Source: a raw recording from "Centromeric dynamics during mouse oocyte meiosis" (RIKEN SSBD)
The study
Confocal time-lapses of mouse oocytes in meiosis, on SUMO, PIAS ligases, Sgo2 and PP2A at centromeres, and on centromeric cohesion.

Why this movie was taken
It is one of several recordings of oocytes expressing mNeonGreen-CENP-C, from Sgo2-/- and Sgo2+/+ genotypes, presumably for comparison; this one is Sgo2-/-. Left: fluorescence, a maximum projection of 21 planes 1.2 µm apart, so depth is lost and overlapping objects merge. Green is mNeonGreen-CENP-C, which targets kinetochores; magenta is not named for this set and is probably H2B-mCherry (chromosomes). Right: transmitted light, middle plane only. 0.068 µm per pixel, each panel about 30 µm wide. 398 frames, about 1.81 min apart, from 0 to 716.7 min; the meiotic stage at the first frame is not recorded, and no treatment is stated. Jumps of the whole field are probably the microscope re-centring. Smoothed, gamma 0.8, one fixed contrast per channel for this movie, bleaching uncorrected, so a weak channel can show mostly background. The recording was not chosen for what it shows and may be uneventful.

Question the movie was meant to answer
How do the chromosomes and the CENP-C signal behave over time in an oocyte lacking Sgo2?

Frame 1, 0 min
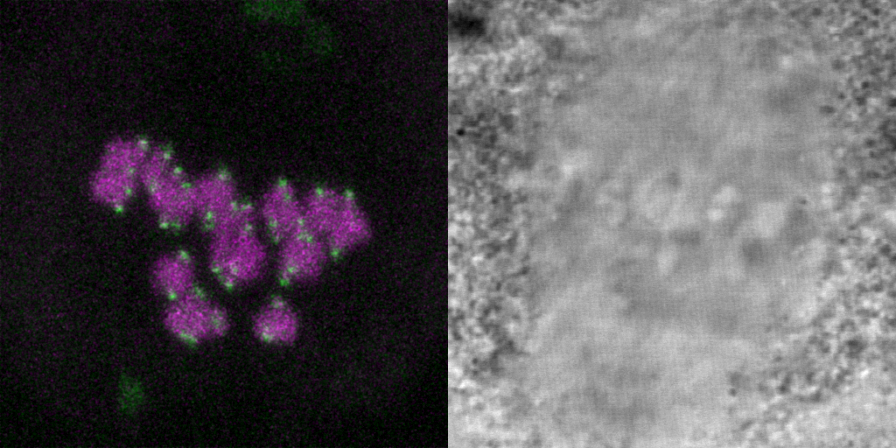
The oocyte is in meiosis I, probably prometaphase, with its condensed chromosomes gathered into a loose, still irregular band. In mouse, 20 bivalents, each a pair of homologues joined by crossovers and arm cohesion, attach to a spindle built without centrosomes. CENP-C marks the inner kinetochore, and the two sister kinetochores of each homologue normally act together, facing one pole. Here CENP-C spots sit at opposite edges of several chromatin masses, as expected for bivalents being stretched between poles, although the projection merges neighbours and prevents a count. Two or three masses lie off the main band, so alignment seems incomplete. The granule-poor zone around the chromosomes in transmitted light probably holds the spindle, which is not labelled.

At anaphase I, separase cleaves Rec8 cohesin along the arms. In normal oocytes Sgo2 brings PP2A to centromeres, keeping Rec8 there dephosphorylated and uncut, so sisters stay paired until meiosis II. Other work shows that Sgo2-deficient oocytes complete meiosis I but then carry separated single chromatids. The movie can test whether homologues still align and part here, and whether paired CENP-C spots later come apart. Arm cohesion does not need Sgo2 at this stage, so intact bivalents are unsurprising.

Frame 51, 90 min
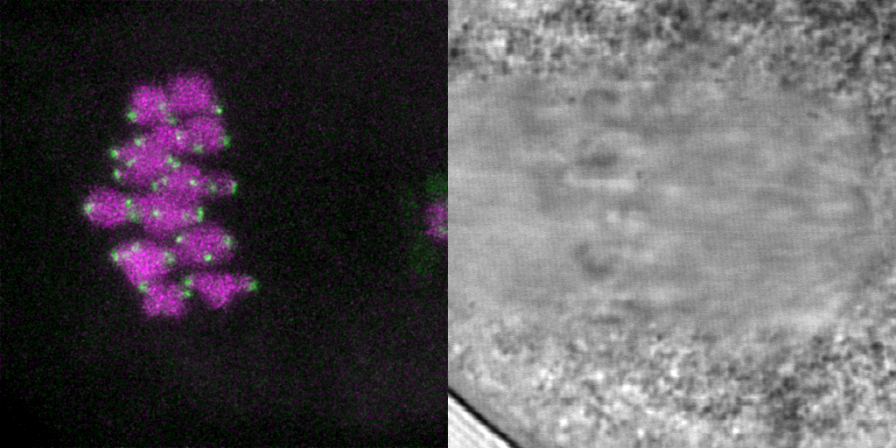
Most bivalents congress and biorient over these 90 minutes, moving the oocyte from prometaphase toward metaphase I. The loose band becomes a compact plate by about 60–76 min, and the chromosomes then lie lengthwise along the spindle axis with CENP-C spots at their opposite tips. That stretching probably means their homologues are attached to opposite poles and pulled against intact arm cohesion. Plate and spindle zone turn together, and fine streaks now run across the plate, consistent with microtubule bundles.

Congression also fails or reverses. From about 4 to 18 min one bivalent-sized mass lies near one spindle end, then is lost from view. At 25–27 min a similar mass leaves the plate's edge and moves about 10 µm in 5 min, at up to 2.5 µm/min, reaching the opposite spindle end by 31 min; it is still there at 90 min. It may be the same bivalent crossing the spindle. The rapid poleward run suggests that both its homologues are now drawn to that pole. A diffuse patch at each spindle end may mark pole material. Loss of Sgo2 impairs congression and biorientation in other work (PMC3816256), but wild-type oocytes can also have stray chromosomes, so one cell cannot assign cause. No homologues have separated.

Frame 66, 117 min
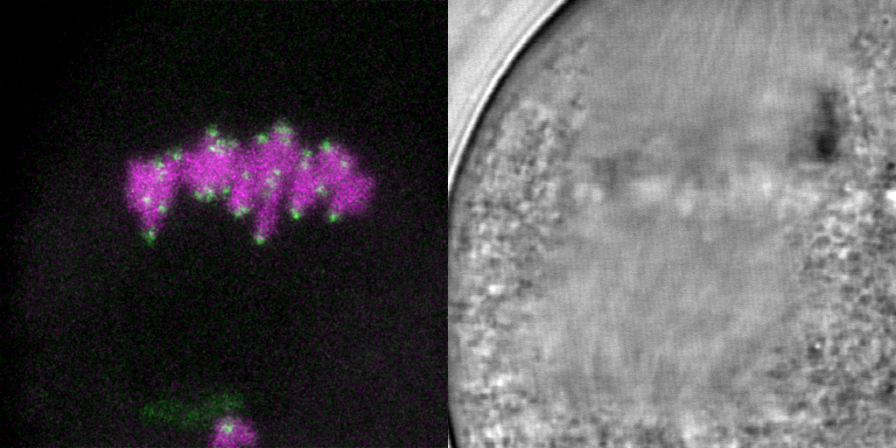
The oocyte remains in late prometaphase or metaphase I, with its bivalents still under tension and no homologues parting. CENP-C spots stay along both faces of the plate, and some chromosomes taper toward a spot at the tip, probably where kinetochore microtubules pull on centromeric chromatin while arm cohesion holds the homologues together. Alignment remains dynamic: bivalents at the plate's ends protrude poleward, most clearly at 108–112 min, but by 117 min most have rejoined a ragged plate.

The plate turns by roughly a quarter. The spindle zone, stray chromosome and nearby cortex appear to turn with it, so the oocyte probably rolled as a whole rather than pivoting its spindle internally.

The stray chromosome stays about 16–18 µm from the plate. It carries several CENP-C spots, so it retains kinetochores, but shows no lasting congression. The diffuse patch beside it now lies across the spindle end, strengthening its tentative reading as pole material, although off-target fluorescence remains possible.

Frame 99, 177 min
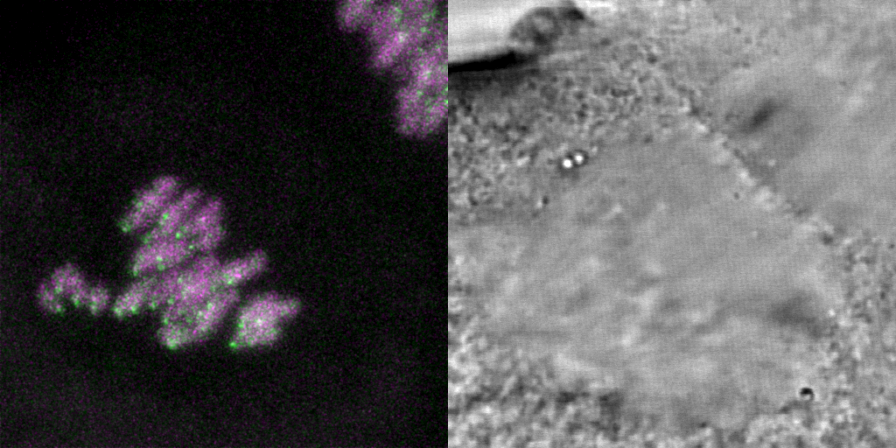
The oocyte enters anaphase I: the plate splits at about 168 min and the two sets are clearly apart by 170 min, so arm cohesion has probably been cut by separase; arm loss does not need Sgo2. Until then the bivalents tighten into a compact plate with CENP-C along both faces. At 166 min one small mass already sits poleward with CENP-C at its leading side. It holds only about a quarter of an isolated bivalent's chromatin, so it could be a small homologue or a single chromatid that left early.

By 177 min the groups lie about 20 µm apart. Many chromosomes are slender rods along the spindle axis, with CENP-C spots at poleward tips, as expected when kinetochores lead and arms trail. The cortex beside the spindle begins to bulge and fold at 171–175 min, and from 173 min a row of granules forms across the midzone, probably marking the future cleavage plane; completed cytokinesis is not shown.

The stray bivalent, compact until 168 min, reappears poleward of one group as a curved, multi-spotted chain over 5 µm long. Its arms have probably let go as well, but all of its parts lie on one side, which would cause missegregation. Projection leaves sister separation unresolved.

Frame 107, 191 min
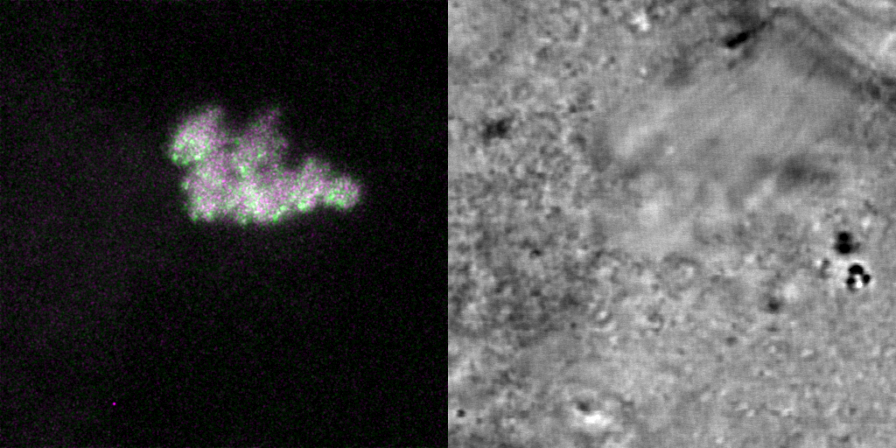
The oocyte passes from anaphase I into telophase I, and the chromosome set still in view draws together. The separate rods seen through 182 min shorten and pack side by side from 184 min, leaving by 191 min a lobed mass about 13 µm wide. CENP-C spots remain mainly along its poleward edge, with arms pointing back toward the midzone, so kinetochores still lead. A more diffuse CENP-C-channel haze over the chromatin makes sister spots harder to resolve.

The curved stray mass joins this set by about 182–184 min. If it comes from the stray bivalent, both homologues now share one side, but leading anaphase chromosomes remain possible.

The midzone row of granules sharpens by 180–182 min into a smooth boundary with clear space beyond, so the new cell surface probably forms where that row lay, and the cleavage furrow has cut in about 12 min after chromosomes began to part. Streaks consistent with midzone microtubules run toward it. The granular cytoplasm suggests this set stays in the oocyte. With its partner set out of view, completed cytokinesis is unproven.

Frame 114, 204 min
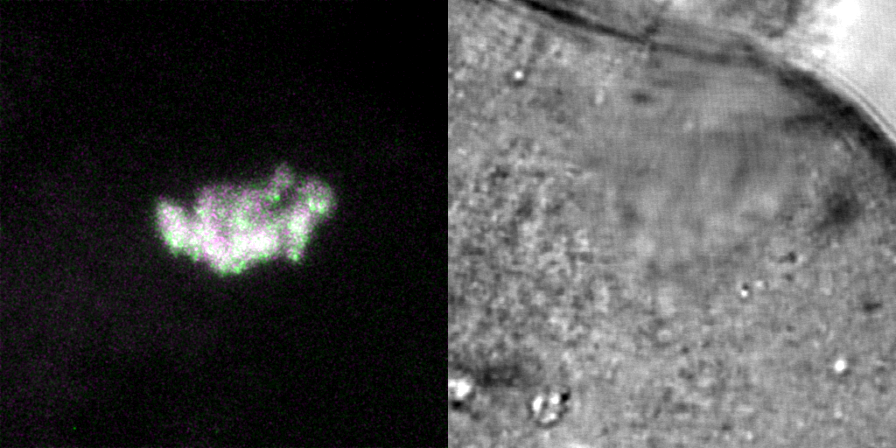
The oocyte stays in telophase I, and its retained chromosomes settle into a broad crescent about 12 µm wide. The ragged lobes that pointed toward the midzone at 191 min flatten by 199 min, probably as trailing arms are drawn in, and after that the shape changes little. Chromatin remains condensed, with rod-like chromosomes at the flanks and no sign of a nucleus. Mouse oocytes normally go straight to meiosis II without an interphase.

CENP-C still lines the convex, poleward side, and one flanking rod carries a spot at its poleward tip. From 199 min, however, a bright CENP-C focus persists deeper in the set, nearer the midzone. It may be a lagging or turned kinetochore, or the second homologue of the stray bivalent; projection overlap is also possible. Separated sisters cannot be identified yet.

A granule-poor, faintly streaked zone, probably the remaining midzone spindle, still spans the roughly 12 µm to the smooth boundary. Granular material beyond may be the polar body, but completed abscission is not shown.

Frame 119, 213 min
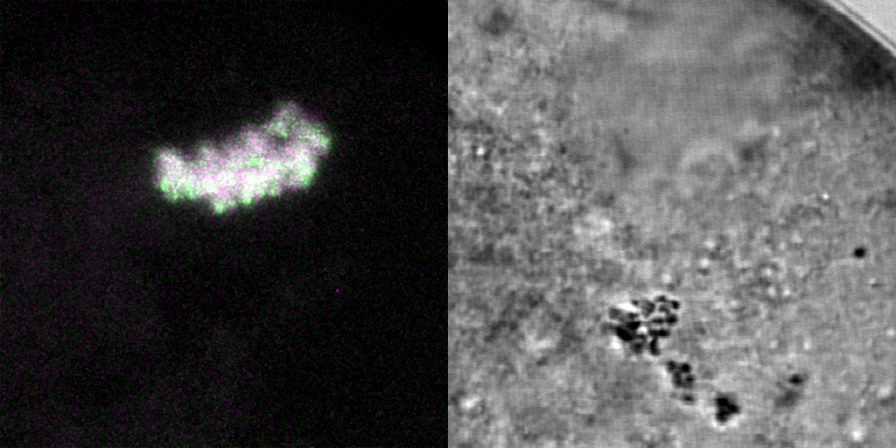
The retained chromosomes keep packing together in late telophase I, with no sign yet that a metaphase II plate is forming. The crescent becomes a flatter, slightly tilted band, still about 12 µm long but thinning along the spindle axis from about 6 to 5 µm. A rod at one flank merges into the set by about 209–211 min. Trailing arms are probably being drawn in, although a set turning in depth could look similar.

CENP-C spots still concentrate on the poleward side, so most kinetochores keep their anaphase orientation. The inner CENP-C focus persists as a short bar through 211 min but is less distinct at 213 min, leaving a lagging kinetochore unproven. Sisters remain unresolved, so loss of centromeric cohesion cannot be judged.

Chromatin stays condensed, and the set holds its place relative to the nearby cortex. Granule clusters, perhaps lipid droplets or vesicles, enter the imaged cytoplasm poleward of it, partly through focus and field shifts.

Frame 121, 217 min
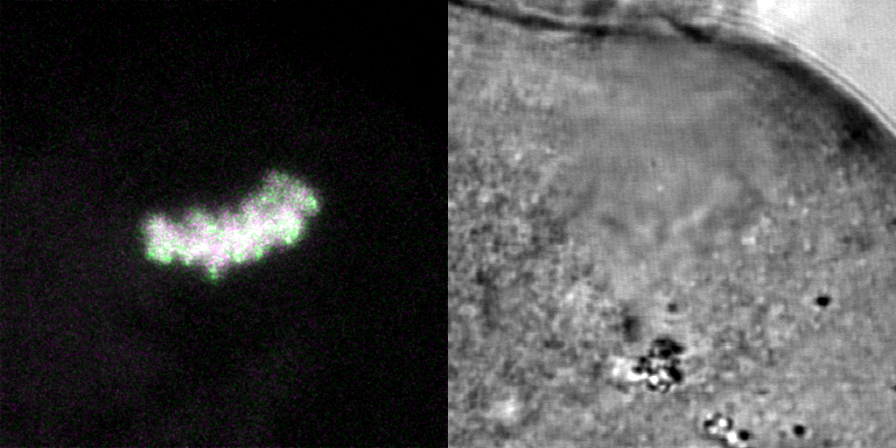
The oocyte remains in late telophase I, and its retained chromosomes stay packed in a bent band without starting a metaphase II arrangement. One poleward bump narrows over these 4 minutes into a CENP-C-tipped projection about 1.5 µm long. Probably a kinetochore there is still being pulled by microtubules, which would fit a spindle that is not fully dismantled. It could belong to a whole homologue or a single chromatid, since one tip in projection cannot distinguish them.

Most other CENP-C spots still line the poleward side. The inner focus is no longer distinct, which further weakens the lagging-kinetochore reading.

The chromosomes and cortex shift together, keeping about 11–12 µm between them, so the set has not migrated toward the surface. The granule-poor zone narrows around the chromosomes and widens toward the smooth boundary, consistent with half of the telophase spindle. The boundary now shows a kink with material beyond, possibly the polar body's edge, but abscission remains unproven.

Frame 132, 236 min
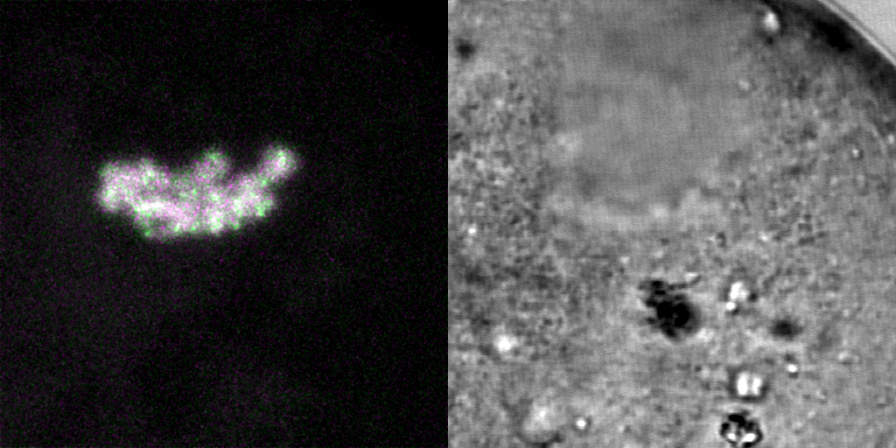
The oocyte begins to loosen its retained chromosome set, probably leaving telophase I for prometaphase II without forming a nucleus. The packed band opens gradually: small lobes rise on its midzone side from about 224 min, and by 236 min two stand out on narrow necks, one central and one at a flank. The set widens from about 12 to 14 µm and dims, as expected when condensed chromosomes spread apart, although bleaching could contribute.

Kinetochore orientation also becomes more mixed. The CENP-C-tipped poleward projection shrinks away by about 229 min, and CENP-C spots now appear on the midzone-side lobes as well as along the poleward rim. Probably the anaphase half-spindle is being remodelled and kinetochores are losing their uniform poleward pull, though turning in depth could contribute. The granule-poor zone becomes rounder, with the chromosomes still at its poleward border.

Each lobe could be one or several chromosomes, and no sister pair can be followed apart, so loss of centromeric cohesion remains untested.

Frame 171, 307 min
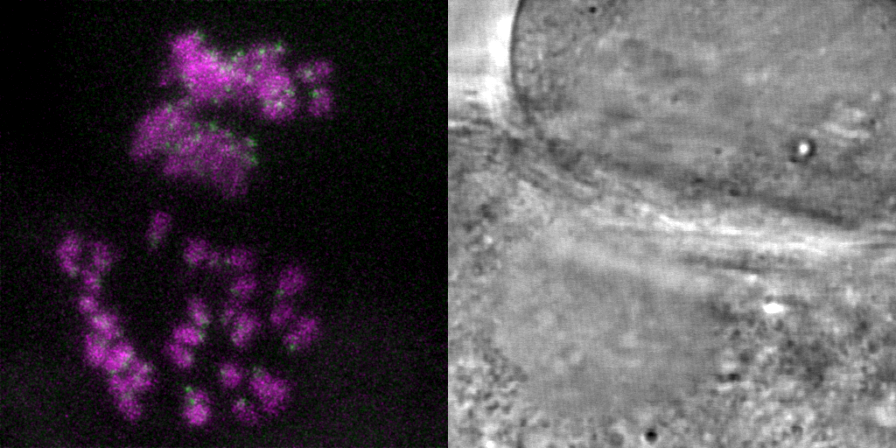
The oocyte enters prometaphase II, and its retained chromosomes break up into many separate bodies rather than forming a plate. The lobes lengthen by 249 min, two small masses stand free by 256 min and a third by 265 min, and between 271 and 296 min the set opens into a rough ring at the granule-poor zone, probably chromosomes distributed around the new spindle. As the set opens, the CENP-C-channel haze over chromatin drops about fourfold by 260 min, far more than the H2B signal, and CENP-C is again confined mainly to spots. By 307 min the bodies are scattered over about 18 µm.

Many bodies are only 1.5–2 µm long and seem to carry one CENP-C focus. At least 25 can be told apart at 296–307 min, more than the roughly 20 expected if sisters stayed paired, and isolated ones hold roughly a fifth of an isolated bivalent's chromatin signal. Both favour single chromatids, as described for Sgo2 loss. Overlap prevents a firm count, and intact dyads also scatter in prometaphase II.

The polar body is in view from about 300 min, large and bounded from the oocyte, making completed cytokinesis likely. It holds two condensed chromatin groups plus a few small bodies. By 307 min one group is made of parallel rods with CENP-C mostly along one edge, which looks more like an unresolved telophase set than a second division.

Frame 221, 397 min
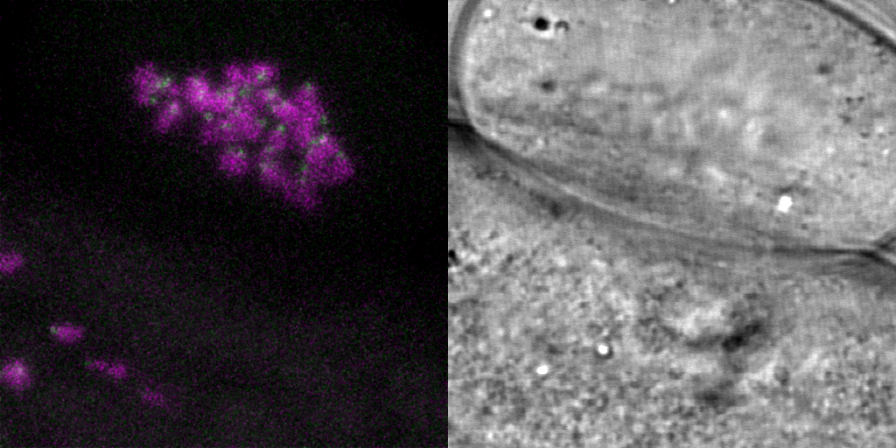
The oocyte is still in prometaphase II, and its chromosomes form no plate while they remain visible. Through 338 min they stay scattered as many small bodies, and a few lie well outside the main group. Two thin bodies about 4–6 µm long appear at 338 min, one with CENP-C near both ends, but the frames just before and after show one of them as two separate rods end to end. They are therefore more likely chromatids passing in line than a sister pair being stretched. Later, slender rods lie roughly parallel, and one at 397 min has a single CENP-C spot at its tip. This suggests single telocentric chromatids pulled by microtubules, which would fit lost sister cohesion and failed biorientation, but no pair was seen to separate. From about 345 min the field follows the polar body and most oocyte chromosomes are out of view, so a later plate cannot be excluded.

The polar body's two chromatin groups merge by about 338 min into one lobed, condensed cluster with CENP-C throughout, arguing against lasting segregation into two sets. Its outline is now rounded, about 30 µm long and unusually large, supporting completed cytokinesis.

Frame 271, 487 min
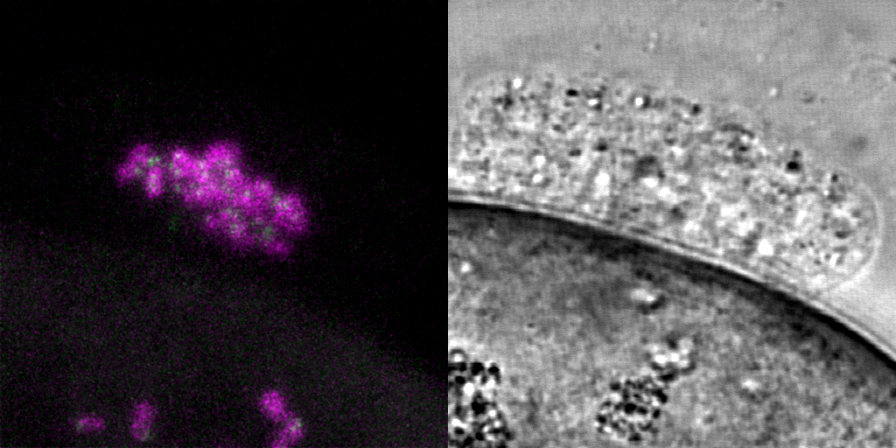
The polar body swells and then probably lyses at 435–437 min, while the oocyte stays in prometaphase II without a plate. Between 428 and 435 min its taut outline rounds up, its depth rising from about 21 to 26 µm, and it presses a deep smooth pocket into the oocyte, suggesting rising internal pressure. At 437 min its edge is faint while the pocket is still there; by 439 min the oocyte surface has sprung back to a convex curve and the polar body lies slumped and granular over it. Sudden release of pressure by membrane failure fits this order better than a focus shift, and the state lasts to 487 min. Its chromatin, which had been tightening slowly, shrinks abruptly at the same step and then barely changes shape, suggesting that active forces have stopped; CENP-C spots remain.

Oocyte chromosomes visible at 439–473 min lie scattered across nearly 30 µm, more than 260 min after anaphase I. Many are short rods, some with one CENP-C spot at a tip. This makes the plate left open earlier unlikely, at least through 473 min, and supports single chromatids, which lack a sister to biorient against. Most are out of view by 487 min, and no separation event was seen.

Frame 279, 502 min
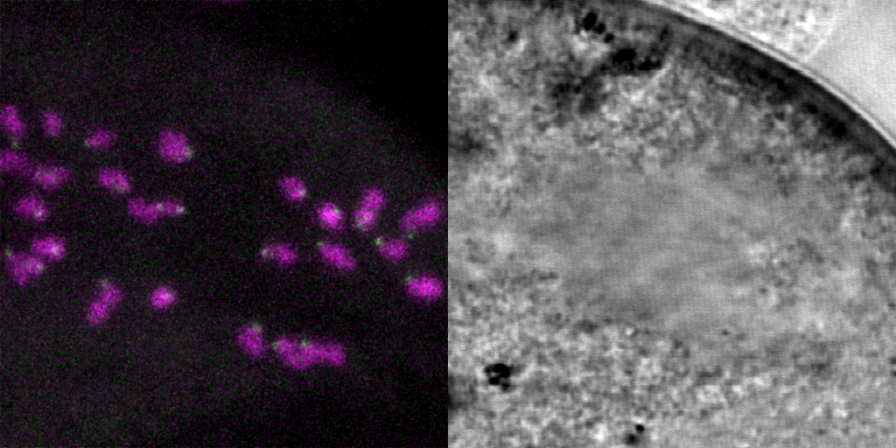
The oocyte remains in meiosis II without a metaphase plate, now about 335 min after anaphase I began. As the field moves back to it, its chromosomes prove to be scattered over at least 30 µm around an oval granule-poor zone with faint lengthwise streaks, probably the spindle. At least 25 bodies are visible and more are cut off, exceeding the 20–21 expected if sisters stayed paired, even with the stray bivalent. With many small rods tipped by one CENP-C spot, this strengthens the single-chromatid reading.

The chromatids keep moving: a clump beside the spindle at 493–496 min appears to come apart by 500 min, and at 502 min most bodies lie toward the zone's two ends, leaving its middle sparse. Most rods that can be read, however, point their CENP-C tip inward, toward the middle of the scattered set, with the arm outward, so they do not look like chromosomes being drawn to two outer poles. Probably each kinetochore holds spindle microtubules at the zone's edge with no sister to balance it; synchronous anaphase II is not shown.

The polar body stays slumped, its chromatin unchanged through 496 min, as expected after lysis.

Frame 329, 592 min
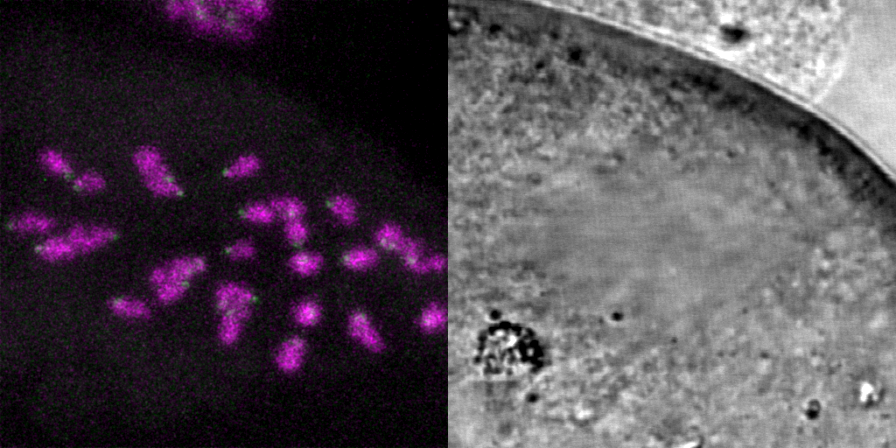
The oocyte stays in a condensed, prometaphase-like meiosis II state about 425 min after anaphase I began, with no metaphase plate and no lasting split into two sets. Its chromosomes keep rearranging: they crowd toward one side of the granule-poor spindle zone by 578 min, leaving its middle sparse, yet at 592 min they are spread across it, though field and depth shifts contribute.

Short rods with one CENP-C-tipped end persist, and roughly 25 bodies are visible at 592 min, again fitting single chromatids. Over this interval about 85% of the separate rods away from the centre have CENP-C on the side facing the middle of the set, with arms outward, and this holds on both sides of the spindle zone. Probably they bind spindle microtubules while motors on the arms push outward, and without a sister they cannot balance at the equator. Some larger bodies with several CENP-C spots could be overlaps or remaining pairs.

The polar body's condensed chromatin is back in view from about 576 min, still clustered.

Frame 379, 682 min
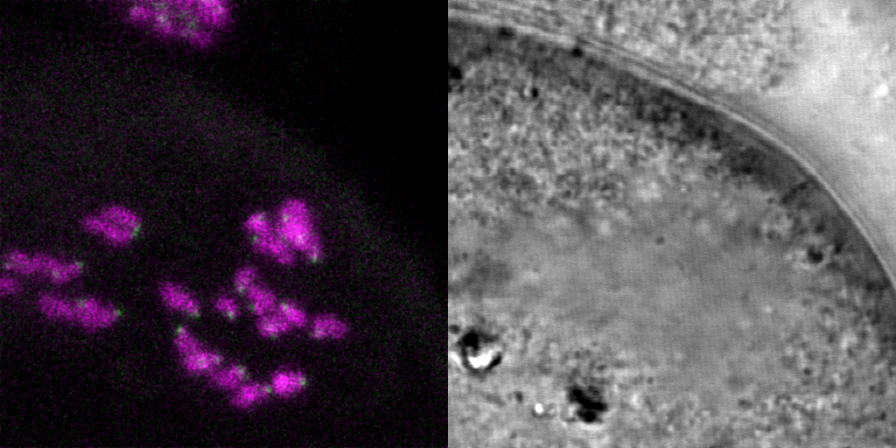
The oocyte remains in a condensed, prometaphase-like meiosis II state about 515 min after anaphase I began, and its chromosomes keep moving without forming a stable plate or two sets. Clumps form and loosen: a ring-like cluster near the cortex at 607 min is larger and irregular at 623 min, and no such cluster remains on that side at 637 min. Three loose rows at 668 min become denser groups by 682 min, when overlap and cropping leave fewer than 20 distinct bodies. Single chromatids probably attach to microtubules and keep being repositioned, because no sister provides opposing tension. Many slender rods with one CENP-C-tipped end fit this, and the tips keep facing inward: about 85–90% of readable rods do so from 594 to 661 min, and nearly all at 662–679 min, so the arrangement outlasts the reshuffling. By 682 min too few rods stand apart to judge.

A granular patch lies inside the granule-poor zone from about 607 to 652 min, then is gone. The spindle may be irregular or shift in depth; one plane cannot decide. The oocyte cortex stays smooth with no second polar body forming in view, while the old polar body's chromatin remains condensed and clustered.

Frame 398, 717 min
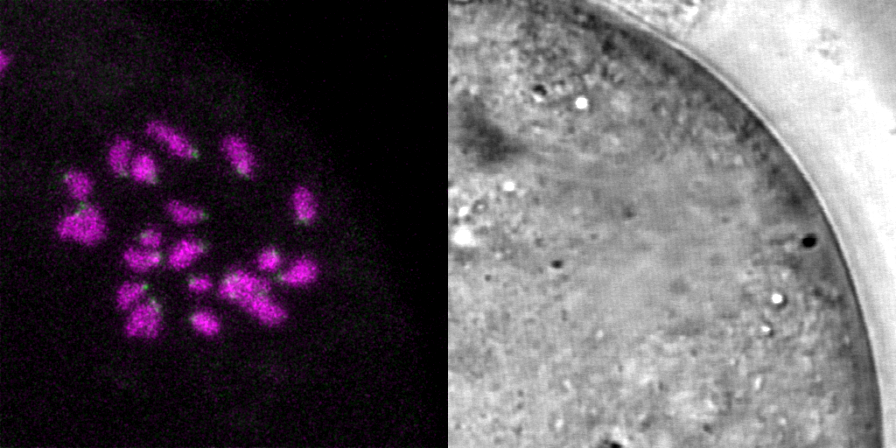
The oocyte ends the recording in a condensed, prometaphase-like meiosis II state, about 550 min after anaphase I began, with no stable plate, nucleus or second polar body in view. Its chromosomes keep rearranging: they form a curved row at 688 min, spread across more than 20 µm by 693–706 min, and draw into a rough ring about 18 µm wide by 717 min.

Many peripheral rods in this ring carry CENP-C at the end facing inward, with arms outward. Their kinetochores probably hold spindle microtubules while motors push the arms away, though a spindle seen end-on could also look ring-like. About 20 bodies are distinct now, several perhaps overlapping, so this frame alone would not exclude paired sisters. Single-tipped rods and earlier higher counts still favour single chromatids.

Unfertilised oocytes normally arrest in metaphase II, so persistent condensation is expected; the missing plate is the abnormal part. It fits cohesion lost around anaphase I without Sgo2, but that loss was never seen directly.

